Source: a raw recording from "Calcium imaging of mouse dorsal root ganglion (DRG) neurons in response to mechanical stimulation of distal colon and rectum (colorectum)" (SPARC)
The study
The authors image whole DRGs ex vivo, still connected to the distal colon and rectum, to map which sensory neurons respond to mechanical stimuli (distension, mucosal shear) and to chemicals applied to the colorectum.

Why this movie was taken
It is one of many recordings made to survey responses across ganglia, not chosen for what it shows; it may be uneventful. It shows the T13 DRG of mouse 20200618 (male, 25.8 weeks, saline group). Per the file name, the stimulus is fluid flow along the colorectal lining (mucosal shear; 20-30 ml/min in the study); onset times are not recorded. VGLUT2 sensory neurons express GCaMP6f (brighter when calcium rises); only a small share serve the colon. Top: widefield fluorescence, reduced in size. Bottom: same field, aligned, each spot's rise over baseline relative to its surroundings (black none, white 4%), lightly smoothed in space and time; it hides field-wide changes, and focus shifts, movement or debris can light it up. Rings or crescents there when tissue shifts are probably dust. 175 frames, about 35 s (timed from this mouse's other recordings), one in 12 kept, so brief events can be missed. Scale unknown.

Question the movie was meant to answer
Do any neurons in this ganglion change calcium during the recording, and if so, where, when and for how long?

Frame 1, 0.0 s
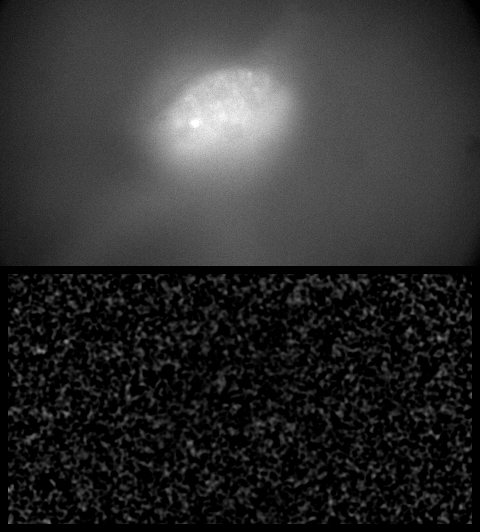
The ganglion is at rest, or at least no neuron stands out from its baseline. This T13 DRG houses the cell bodies of spinal sensory neurons, whose axons split to reach peripheral tissue and spinal cord; only a few are likely to innervate the colorectum. Flow along the mucosa should deform their endings, probably directly through mechanically gated channels or indirectly through signals from the epithelium. If spikes reach the soma, voltage-gated channels admit calcium, GCaMP6f binds it and brightens; in other neurons this indicator rises within tens to hundreds of milliseconds and decays over roughly a second or less after brief firing, longer after trains.

The VGLUT2 neurons give the oval ganglion its glow, packed as faint mottled somata that blur together out of focus, while the dim bands leaving its two ends are probably nerve or root. One soma is much brighter than its neighbours, but brightness alone cannot separate strong GCaMP expression from high resting calcium or a damaged cell. It has no matching rise in the baseline-corrected view, where the ganglion shows only the same fine speckle as the surroundings. A responding neuron should appear as a compact, soma-sized rise that persists or recurs in place.

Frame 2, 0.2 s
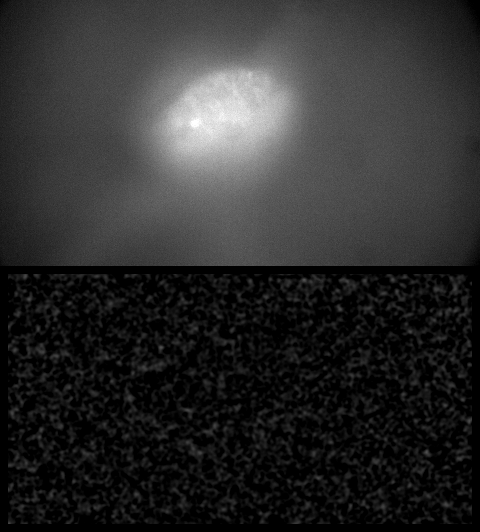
No neuron in the ganglion shows a calcium rise over these 0.2 s. The bright soma stays as bright as before and has no rise over its baseline, so it is not in the middle of a visible transient; steady high expression or steadily raised resting calcium both still fit. The speckle in the baseline-corrected view is fainter, but it fades outside the ganglion as well as inside, so it reflects noise rather than neurons losing calcium, and no soma-sized spot holds its place from one frame to the next.

Because GCaMP6f can brighten within this interval, a strong burst reaching an in-focus soma should have begun to show. A single spike might still be lost, since its small signal would be diluted by glow from out-of-focus neurons. Silence here says nothing yet about shear sensitivity, because the flow may not have started.

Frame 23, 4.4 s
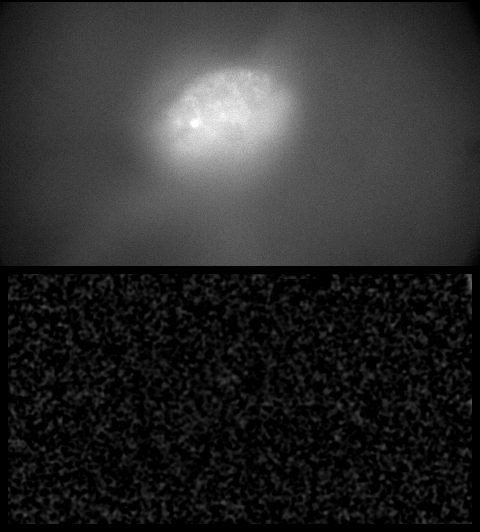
No neuron shows a convincing calcium rise in these 4 s; the ganglion itself has probably moved a little. A faint, elongated rise along its margin beyond the bright soma wavers from 0.8 s, is strongest near 3.0 s and is gone by 4.4 s. It is a crescent bordering a darkened patch, not a compact soma, which fits the ganglion's edge tilting or shifting better than GCaMP6f binding calcium. The somata stay about equally sharp, so any change of depth is small, but by 4.4 s the field's border has begun to move, as if a sideways shift were starting. The pull could come through the attached nerve from gut contraction or the start of flow, or from bath drift; none can be singled out.

A small spot near the ganglion's centre wavers from about 2 s, peaks near 3.6 s at under 1% and is weaker at 4.4 s. It could be a weak somatic transient, but it lies at the edge of a fixed dark disc, probably a dust shadow, so a slight shift would light it up and it does not count as a response. The bright soma shows no rise.

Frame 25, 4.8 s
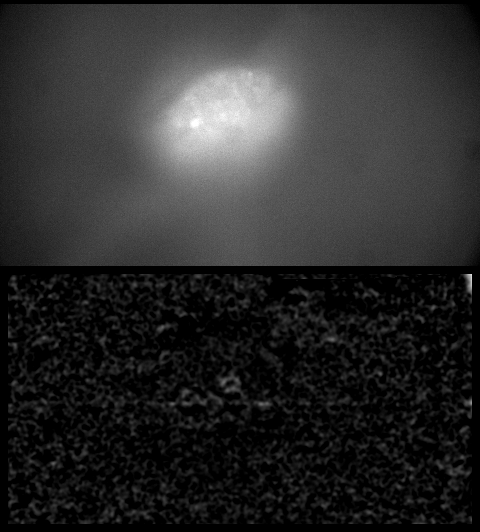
The ganglion shifts abruptly between about 4.2 and 4.6 s and remains displaced at 4.8 s, by a little under half the bright soma's width, with no neuron showing a calcium rise that can be separated from this movement. Several weak marks appear together: a broken ring near the ganglion's centre, arcs beside the bright soma, and patches outside the tissue. A straight row also crosses the ganglion and continues past it, which no cell could produce; it is probably a fixed camera line displaced by realignment. The somata stay about as sharp as before, so the movement is mainly sideways. Gut contraction or flow onset could tug the ganglion through its nerve, but neither is shown.

The ring and the arcs outline fixed dark discs, larger than most somata, that recur in the same places in other recordings of this ganglion, so they are almost certainly dust shadows and not neurons. Cytosolic GCaMP6f, largely excluded from the nucleus, can make an active soma brighten as a ring, but such a ring would not appear in step with a camera line. Even a jerk of the whole ganglion therefore evokes no visible firing.

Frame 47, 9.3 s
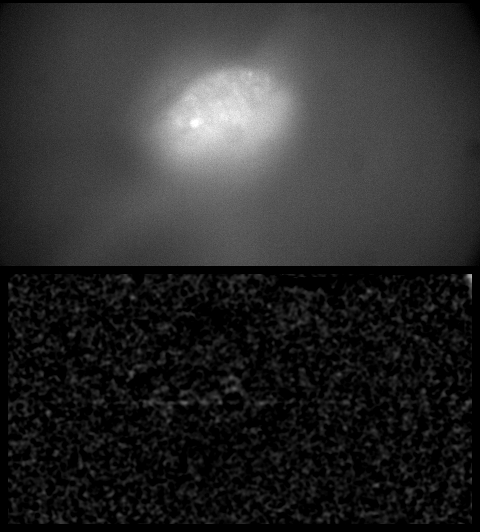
The ganglion stays displaced for about 4 s and then eases partway back, and no neuron shows a calcium rise distinct from that movement. The central ring holds its place from 4.8 to 8.4 s as stacked crescents, with little sign of the peak and decay expected of a GCaMP6f transient. The arcs by the bright soma and the straight camera row last alongside it, and by 9.3 s the ring and arcs have weakened while the row remains in part.

Persistence alone does not favour calcium here, because tissue that settles in a new position leaves dust shadows and edge marks mismatched for as long as it stays there. Sustained firing could also hold one soma's calcium up for seconds, but it would not explain the accompanying marks. The bright soma shows no compact rise of its own. Any shear response by now is absent, too weak or out of focus, if flow has begun at all.

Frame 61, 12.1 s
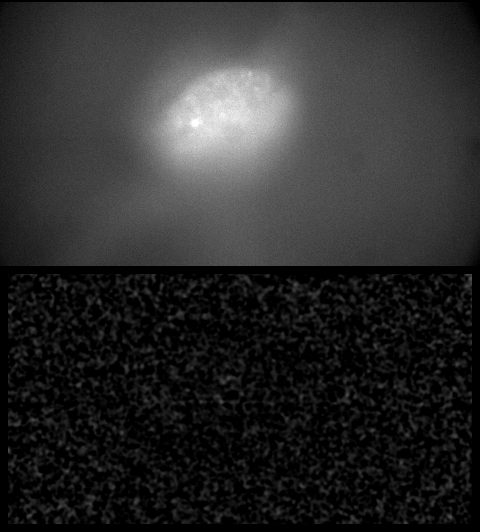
The ganglion continues to settle back toward its starting position, about halfway there by 12.1 s, and no neuron shows a calcium rise of its own. The central ring and the straight camera row weaken together, wavering until about 11.1 s and leaving only traces by 12.1 s. A fast onset followed by a decline over seconds could resemble GCaMP6f clearing after a long spike train, but the camera row, which cannot carry calcium, follows much the same course. This strengthens the case that the ring marks displacement rather than an active soma.

The upper somata are no sharper or softer than during the displacement, so the ganglion is sliding back at nearly constant depth. An abrupt shift with slow recovery would suit a tug on the nerve that then relaxes, perhaps from gut contraction, though bath or stage drift could do the same. With focus steady and the movement marks nearly gone, the quiet baseline is now more informative: no in-focus neuron, including the bright soma, shows strong or sustained firing in the sampled frames.

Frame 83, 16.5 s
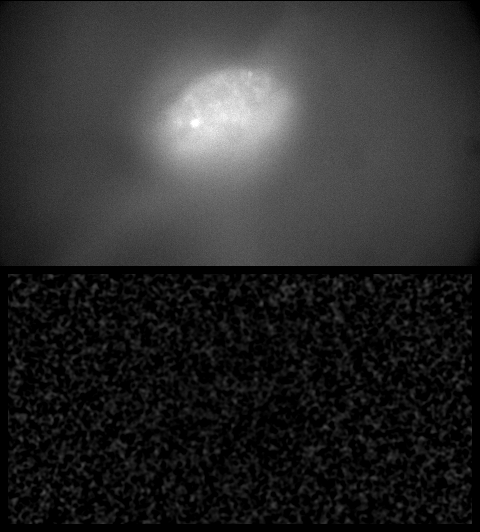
The neurons stay quiet through these 4.4 s: no compact, soma-sized rise appears and holds its place, and the speckle is no stronger over the ganglion than over the surroundings. The last traces of the central ring and the camera row fade into this noise as the ganglion slides nearly all the way back, with about a quarter of its displacement left at 16.5 s.

The ganglion holds its depth meanwhile: its upper somata are as sharp at 16.5 s as at 12.1 s, and the bright soma keeps its width and its baseline. A slow return over more than 10 s suits a nerve or bath relaxing after a tug. With movement small and focus steady, a burst as strong as a few per cent in a resolved soma should be seen, while weak or deep firing could still be lost in the neighbours' glow. Most T13 neurons probably serve other tissues, so silence is plausible even if flow has begun.

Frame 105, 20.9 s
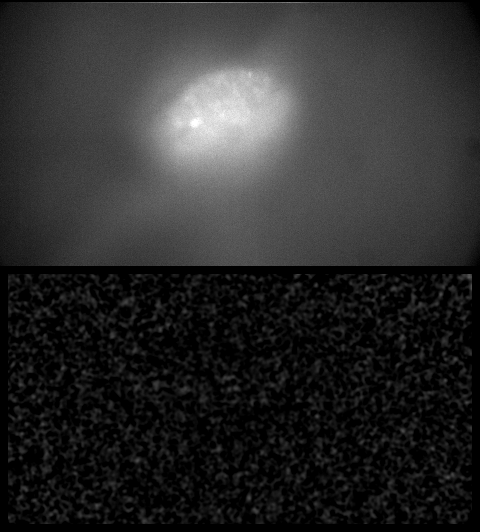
The neurons remain quiet through these 4.4 s, with no soma-sized calcium rise that appears and holds its place. A few faint patches lie near the bright soma at 20.9 s, but they are no stronger than the speckle outside the ganglion and are not traceable through the preceding seconds, so they do not count as firing. The bright soma looks slightly elongated in this frame, toward a dimmer neighbour, but no more than single-frame noise allows, and it shows no rise over its baseline.

The ganglion has nearly regained its starting position by about 19 s and then makes small, brief shifts, with the field's upper border jumping at 20.1 and 20.9 s. These are gentler than the jerk near 4.5 s, and no ring or arcs return. Its somata are marginally softer than at 16.5 s at most, so depth has hardly changed. Small pulls on the nerve or bath movement would suffice. Sustained firing in the resolved somata is unlikely, but brief or deep activity could still be missed, and the flow's timing remains unknown.

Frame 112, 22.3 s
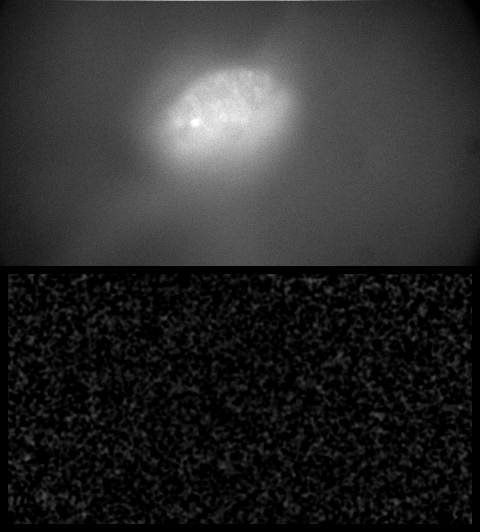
The neurons stay silent through these 1.4 s. The faint patches beside the bright soma at 20.9 s do not hold their place, so they were noise, not the start of a calcium transient. The remaining speckle is equally weak over the ganglion and outside it. A train of spikes in a well-focused soma should leave GCaMP6f raised across several of these closely spaced frames, and none does.

The bright soma keeps its outline within single-frame noise, with no rise over its baseline, so nothing suggests that it or its dimmer neighbour changed calcium. The field's upper border jumps and returns again, so the ganglion is probably still making small, brief movements, without another lasting jerk. Whether mucosal flow is running remains unknown, so this silence cannot yet be called insensitivity to shear.

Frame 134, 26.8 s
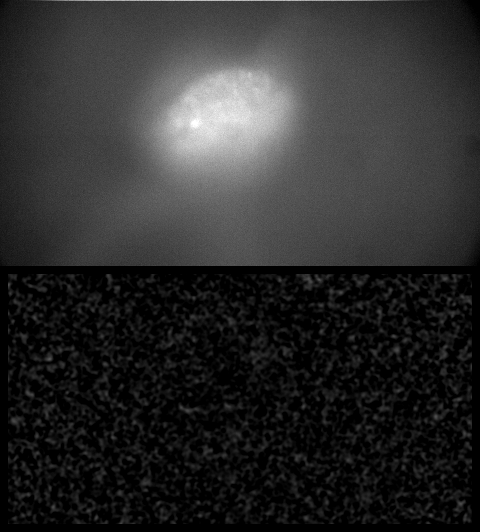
The neurons remain silent through these 4.5 s, with no soma-sized calcium rise that appears and holds its place. The bright soma stays at its baseline, so more than 26 s without a transient now favour strong GCaMP expression or steadily high resting calcium over firing that starts and stops. At 26.8 s two faint, short streaks appear, one beside the bright soma and one near the ganglion's centre. They lie on the lower edges of the same two dust shadows whose upper edges lit up after the 4.5 s jerk, so the ganglion is probably starting to shift the opposite way.

The upper somata are about as sharp at 26.8 s as at 22.3 s, so depth is steady. A very faint, broad patch also shows among the upper somata from about 26 s, too diffuse for one cell and barely above noise. A weak patch recurs near the field's upper border from 23.7 s, but it lies outside the ganglion at the alignment edge and cannot be a responding soma. If flow is running by now, it has not evoked sustained firing in the neurons resolved here.

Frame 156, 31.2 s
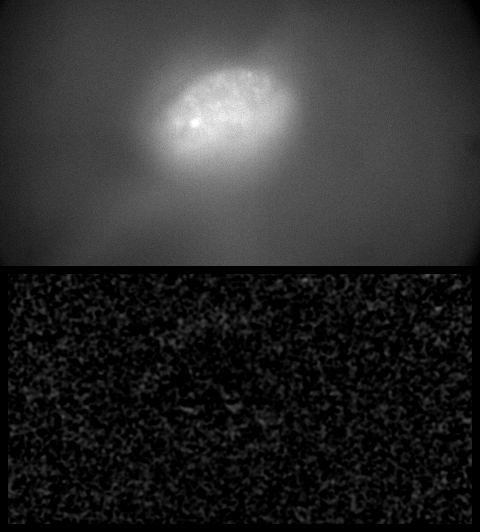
The ganglion is probably shifting again, more gently than near 4.5 s and in the opposite direction, and no neuron shows a convincing calcium rise. Paired crescents on the lower edges of the dust shadows, beside the bright soma and near the centre, grow clearer from about 28.2 s and are strongest near 29.8 s. By 30 s faint patches also lie along opposite margins of the ganglion, as expected when tissue edges move.

One patch among the upper somata, at the end away from the bright soma, deserves caution. It is barely visible at 26.8 s, peaks near 28.4 s at under 1%, wavers through about 30.2 s and is nearly gone by 31 s. Weak firing in out-of-focus neurons could produce that course, but the patch is several somata wide, faint and concurrent with the movement, so a shift or refocusing is likelier. The bright soma keeps its shape and shows no compact rise.

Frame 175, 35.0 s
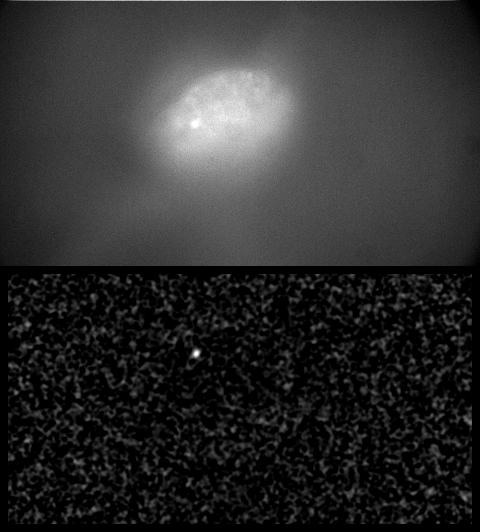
One neuron near the ganglion's margin, three to four widths of the bright soma away from it, probably fires late in the recording, the first convincing calcium rise here. Its compact signal is absent at 33.4 s, just visible at 33.6 s, about 3% by 34.0 s and then nearly flat near 3.4% to the end at 35.0 s. In the raw view the soma brightens by about 6% against its neighbours, far above its own noise. Spikes reaching it probably open voltage-gated calcium channels. In lumbosacral ganglia GCaMP6f shows single spikes up to about 4 Hz but merges them into a raised level at 8 Hz (PMC6513768), so this plateau suggests a train, although sparse sampling could hide dips.

Movement explains it poorly: the faint crescents near the bright soma were present beforehand and do not strengthen with it, and the spot has no paired dark edge. Debris is unlikely too, because in other recordings of this ganglion the same spot, at the same distance from the bright soma, lights up for about 7 s during another shear test and is already raised at the start of a probable distension test. The bright soma stays at baseline. The rise lasts at least 1.4 s, but its decay is unseen as the recording ends. Without flow timing, shear-evoked, spontaneous and tug-evoked firing all remain possible.

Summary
This T13 ganglion holds the cell bodies of spinal sensory neurons. Spikes started at their peripheral endings, including any in the colorectal lining, can reach the soma, open calcium channels and brighten GCaMP6f. For the first 33.4 s, no neuron shows a convincing calcium rise. One soma is much brighter than its neighbours but shows no rise over its own baseline. The ganglion itself moves: it shifts abruptly between about 4.2 and 4.6 s, by a little under half the bright soma's width, stays displaced to about 8.4 s, is halfway back by 12 s and nearly home by 19 s, at almost constant depth. Ring and arc traces follow this course with a camera row that cannot carry calcium, and they outline dust shadows. A gentler shift the opposite way builds from about 26.8 s and is strongest near 29.8 s. Then one neuron near the ganglion's margin probably fires: its compact signal is absent at 33.4 s, just visible at 33.6 s, about 3% by 34.0 s and flat near 3.4% to 35.0 s, when the recording ends.

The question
Yes, one neuron probably changes, but the movie answers the question only in part. Its calcium rises between 33.4 and 33.6 s and stays up for at least 1.4 s, near the margin, three to four widths of the bright soma away from it. Its raw signal grows by about 6% against its neighbours, and the same place is quiet in the earlier frames. The same spot also lights up in two other recordings of this ganglion, for about 7 s in another shear test and at the start of a probable distension test, which makes drifting debris unlikely. Its decay is not recorded here, so the full duration is unknown. Weaker candidates, at the centre near 3.6 s and among the upper somata near 28.4 s, stay under 1% and coincide with movement or dust edges. Brief, deep or ganglion-wide activity could be missed. Without flow timing, the movie cannot show that shear caused the rise.

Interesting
1. The late neuron's calcium climbs within about half a second and then holds level, which suggests a spike train more than a single spike (moderately sure). The full-rate file and any following recording would show its rise and decay.

2. The same neuron is active in another shear recording, is quiet through most of one probable distension recording and shows nothing in a second. Afferents classed as mucosal in lumbosacral ganglia respond to shear but not distension (PMC6513768), so it might be one (a guess). Its raised calcium at the very start of the distension recording fits spontaneous bursts or leftover activity as well. Repeated, timed flow and distension with no-stimulus controls would separate these.

3. The abrupt 4.5 s shift evokes no visible firing, even in the late neuron's resting soma, which stays well enough focused for a rise like the final one to have been seen. A tug alone may therefore be a poor stimulus for it, though one event is weak evidence. The shift and slow recovery might reflect a gut contraction pulling the nerve (a guess). Filming colon and ganglion together, then relaxing the muscle with a blocker applied only to the gut, would test this.

4. The bright soma's lack of change could mean strong GCaMP expression, high resting calcium or damage; the movie cannot separate these, and its core is clipped in the raw view, so its steadiness rests on the baseline-corrected view. A calcium-independent co-marker, lifetime calcium imaging and a viability dye could tell them apart, and brief depolarization would show whether it still responds.

